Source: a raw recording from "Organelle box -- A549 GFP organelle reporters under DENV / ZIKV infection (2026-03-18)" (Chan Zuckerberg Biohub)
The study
Live human A549 lung adenocarcinoma cells, each well carrying one GFP-tagged organelle marker, are imaged in 3D every 6 h on a spinning-disk confocal in two uninfected wells, a dengue-infected well and a Zika-infected well.

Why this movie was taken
It is one of nine MAP4 fields from Zika well D1, collected for systematic comparison with uninfected (A1, B1) and dengue (C1) wells at the same fixed contrast; it was not chosen for any event. Left: GFP-tagged MAP4, a microtubule marker, as a maximum projection that may not span the whole cell depth (reduced in size, gamma 0.7; brightest parts can saturate). Right: label-free phase of the same field, one plane, reconstructed from brightfield. There are only 4 frames, at 0, 6, 12 and 18 h after the first; filming began an unspecified few hours after virus was added, dose not given. Scale 0.353 µm per pixel. No channel reports which cells are infected. Cells can move, divide or detach unseen between frames. Bleaching, drift and focus are uncorrected. Fields of one well may overlap and are not independent replicates.

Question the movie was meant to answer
Do the MAP4-labelled microtubule network, cell shape or cell number change over 18 h in a Zika-exposed well, and does any change differ from the uninfected and dengue wells?

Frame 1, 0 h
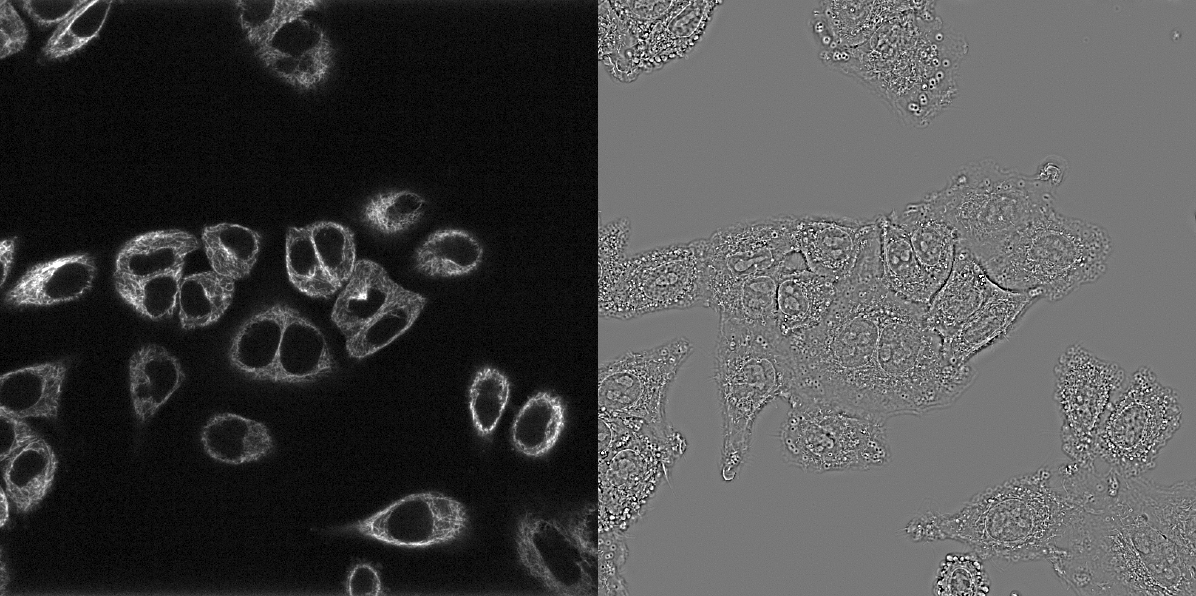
These A549 cells are flat, adherent lung epithelial cells whose microtubules grow largely from the centrosome and Golgi, positioning organelles and carrying cargo. MAP4 binds along the microtubule lattice and stabilises it, so GFP-MAP4 reports the polymer network. Zika replicates on ER membranes beside the nucleus, and in other work, including on A549 cells, it has been shown to gather microtubules into a cage around these sites and the nucleus (PMC13288479). The series asks whether the network, cell shape or cell number shifts here over 18 h.

At this point the cells hold intact interphase arrays: fine filaments wrap the unlabelled nuclei, and no mitotic spindle is evident. Phase shows a cohesive central island and several looser groups, with broad thin margins that lack MAP4 signal, probably because the projection misses the basal layer. One elongated cell bundles microtubules into a tapering process, as polarised cells do. Closely paired nuclei may belong to recent sisters or binucleate cells.

One island cell concentrates MAP4 in a bright patch indenting its nucleus. This could be a centrosomal array or an early viral rearrangement, and a single frame cannot decide. Two neighbours outside the island have tight, bright perinuclear rings and granular cytoplasm, but which cells are infected is unknown, so this frame serves as the reference.

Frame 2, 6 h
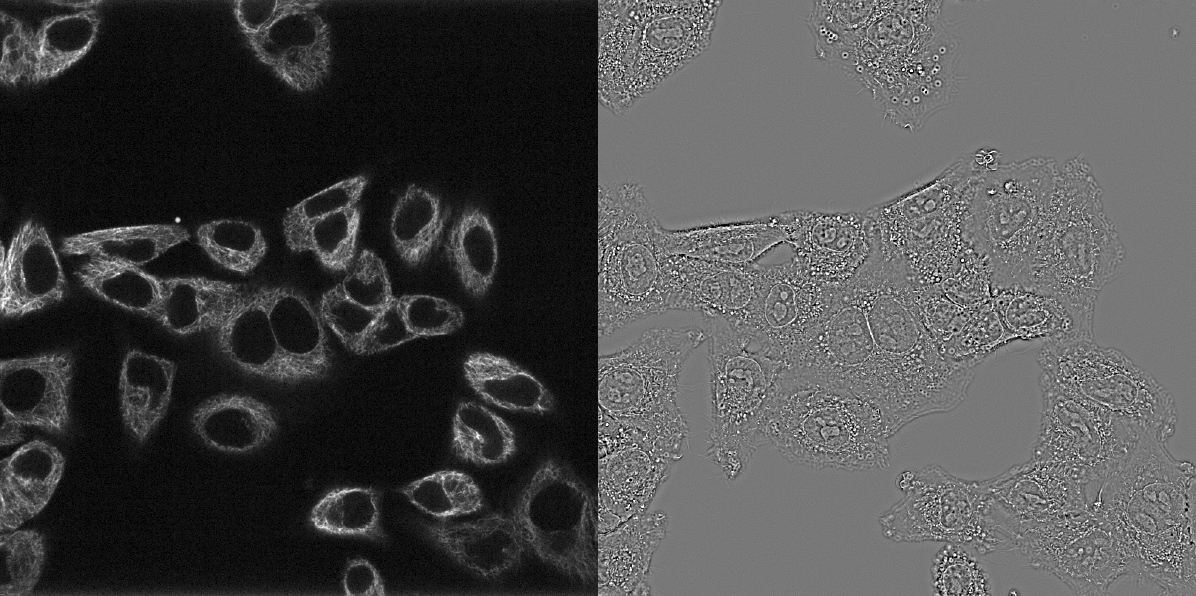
The cells are still growing and spreading, with no visible loss of the microtubule network. Where two island cells lay side by side, one of them carrying the bright patch, four smaller MAP4-outlined cells now sit packed together. The elongated cell near the lower edge has probably also become two. Division explains both best, although mitosis was not caught and migration could contribute.

The patch has no equally bright successor, which weakens the idea of a stable viral cage; a transient centrosomal array, perhaps before mitosis, fits better.

The two cells with tight perinuclear rings, if they are the same pair, have spread and now hold open, filamentous arrays, so their compact state was probably reversible. One has a kidney-shaped nucleus with MAP4 concentrated in the notch. Zika factories produce this shape in other cells, but so can an ordinary centrosome and Golgi. The large paired nuclei remain together, favouring a binucleate cell.

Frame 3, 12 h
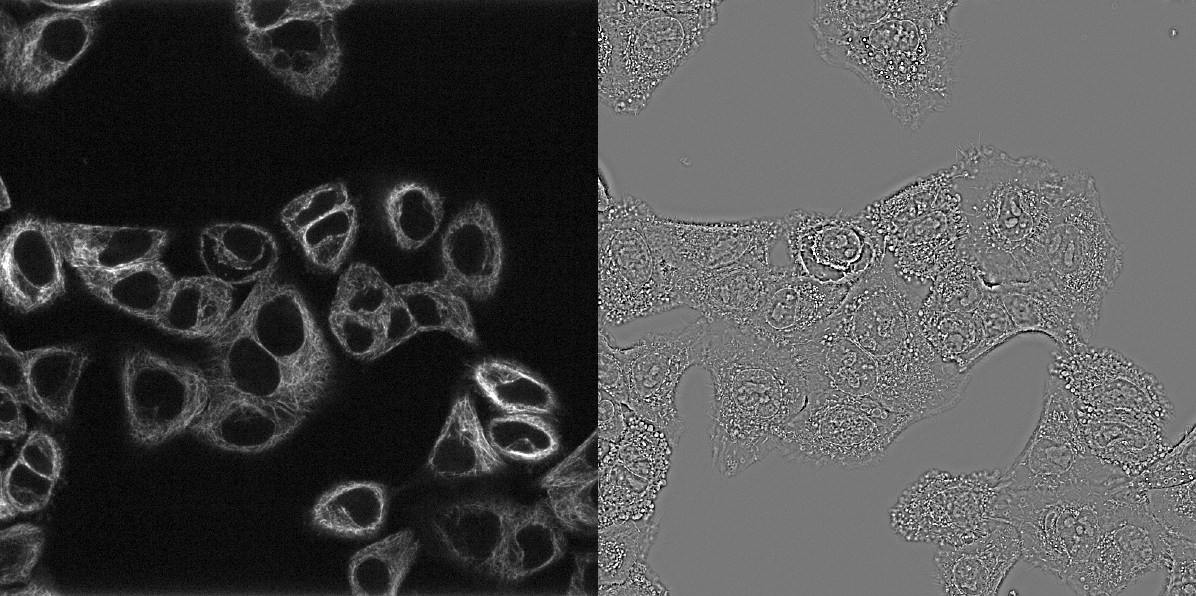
Most cells keep dense, filamentous MAP4 arrays, so the well shows no general microtubule collapse. The slender cell below the island has spread into a broad sheet, and the large paired nuclei have turned together within one fan-shaped network, further favouring a binucleate cell. The four small cells remain together, with no mitosis caught.

The clearest new change is in one upper-island cell: MAP4 now forms an inner and an outer ring with a mostly empty zone between them, and phase shows a strong boundary around the nucleus. Nucleoli appear to persist, arguing against mitosis. A large perinuclear vacuole or a cell inside another would fit; Zika causes ER-derived vacuoles in other cells, but that cause is unproven here.

The two granular cells have probably compacted again, with brighter rims and MAP4 arcs in one nuclear notch. If these are the same cells, the opening at 6 h was not a lasting recovery. A viral cage or ordinary retraction and centrosomal crowding could explain this.

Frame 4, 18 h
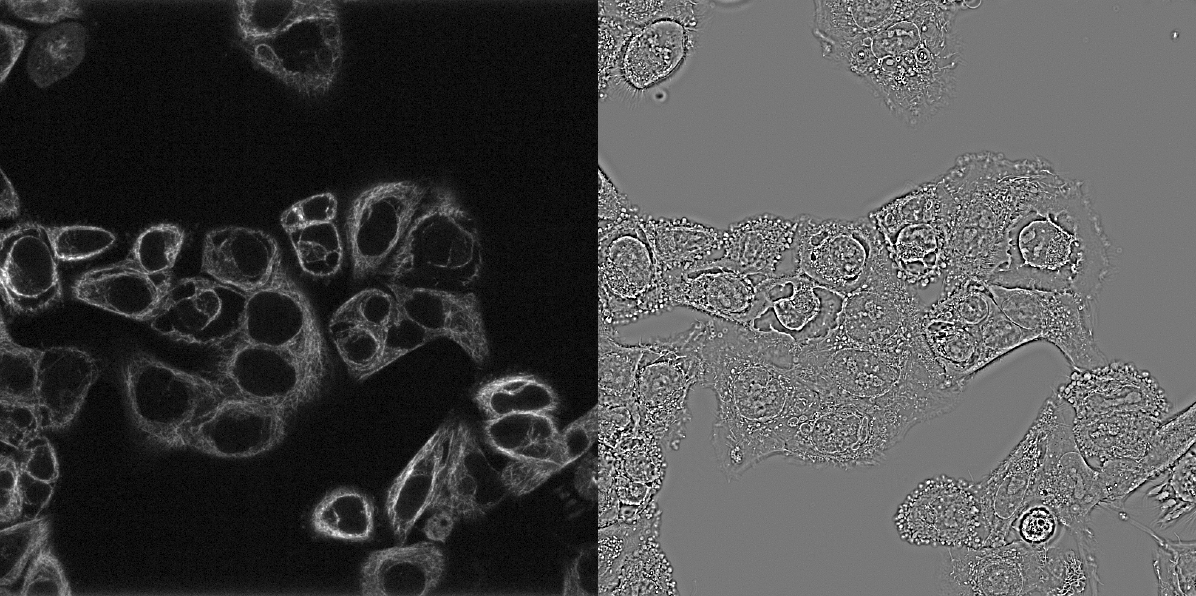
The cells are diverging: many keep full microtubule arrays, while a minority now look stressed or dying. The ring pattern first seen in one cell now has counterparts. A cell just below that one holds curved MAP4 septa around empty spaces, with sharp lobed boundaries in phase. A spread cell at the island's right edge has a thin MAP4 ring around its nucleus and little network beyond, and a cell at its left end has a close perinuclear ring separated by a dark gap from an outer one. Swollen vacuoles pushing microtubules aside would fit; Zika causes such ER-derived swelling in other cells (PMC6971992). The original cell, if correctly matched, has refilled much of its cleared zone with filaments but keeps a sharp phase boundary at its nucleus, so only its network has visibly recovered.

Some cells probably still cycle. Where the left part of the island held one cell, two compact cells now sit apart, probably after an unseen division. In the upper-left group one cell has rounded onto fine retraction fibres, with diffuse MAP4 and a brighter central mesh, as expected if it is entering mitosis, though a dying cell is not excluded.

Near the lower edge, the broad pale sheet has drawn back from its former ground. One pale cell with a nucleus lies just above, so part of the sheet probably contracted or moved, and beside it sits a round body little more than 10 µm across, probably a dying cell or fragment. A neighbour at the right has retracted onto spiky fibres. The granular pair stays compact, one nucleus deeply indented by MAP4, favouring a persistent change. The paired nuclei remain together. Attributing any of this to Zika requires the control wells.

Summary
These A549 epithelial cells use microtubules to hold their shape, position organelles and build spindles. MAP4 binds and stabilises those polymers, so its GFP tag reports the network. At 0 h nearly all cells held filamentous interphase arrays around unlabelled nuclei. By 6 h cells had spread, and some positions held more, smaller cells, probably after unseen divisions. At 12 h arrays stayed dense overall, but one upper-island cell enclosed its nucleus in a mostly MAP4-poor zone bounded by an outer ring. By 18 h several island cells had sharp perinuclear or lobed boundaries in phase, some with MAP4 septa or thin rings. The first cell regained filaments but kept its phase boundary. A granular pair opened at 6 h, then stayed compact with an indented nucleus. Near the lower edge at 18 h, cells retracted and one small round body appeared, while elsewhere one cell rounded up, probably for mitosis. Zika is known to remodel ER and microtubules around the nucleus, in A549 as well as other cells (PMC13288479); that cause is unproven here.

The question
The network changes in a minority of cells: MAP4 rings around a cleared zone in one cell at 12 h, then septa and rings in several at 18 h, while most arrays persist, so there is no general collapse. Cells covered about 46% of the field at 0 h and 54% at 6 h, then stayed near 55%, with individual cells still spreading at 12 h and local retraction by 18 h. Cell number probably rises locally, between 0 and 6 h and again in the left island by 18 h, and may fall near the lower edge; crowding and cells crossing the field edge prevent a reliable net count.

This movie alone cannot make the comparison, but a few sibling fields allow a tentative one. Mean MAP4 signal over cell-covered area fell by about 15% from 12 to 18 h here and in a second field of the same Zika well, rose in two uninfected fields and one dengue field, and was nearly flat in a third uninfected field. High-contrast phase structure inside cells rose from about 2% to 4–5% of cell area in both Zika fields, but ended near 2% in the other four. Cover kept growing in those four and levelled off in the Zika fields. This fits a late change particular to the Zika well, but one well, few fields and no infection marker cannot show that infection caused it.

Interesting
1. Empty compartments surround or press on nuclei in more cells at 18 h than at 12 h. A second Zika field also has cells with cleared zones at 18 h; none as clear was evident in three uninfected fields, and the dengue field showed one body wrapped by a dense MAP4 ring without a cleared zone. Viral ER swelling, stress-induced macropinosomes or cell-in-cell engulfment could explain them. I am confident of the increase here, not its cause. Test with ER and membrane markers, viral envelope or double-stranded RNA staining, and blinded counts across wells.

2. The large paired nuclei stay together and turn from side by side to one above the other within a shared array, suggesting a binucleate cell whose microtubule motors rotate its nuclei. Confidence is moderate. Membrane labelling would test binucleation; frequent imaging with dynein or kinesin inhibition would test the mechanism.

3. At 18 h, one upper-left cell has diffuse MAP4 with a brighter central mesh and a sharp oval phase outline with fine fibres at its edge. Rounded cells with diffuse MAP4 and central fibres also occur in uninfected and dengue wells, so rounding for mitosis is likelier than polymer loss while dying. Confidence is moderate. Minute-scale imaging with DNA, tubulin, caspase and membrane-integrity markers would separate them.

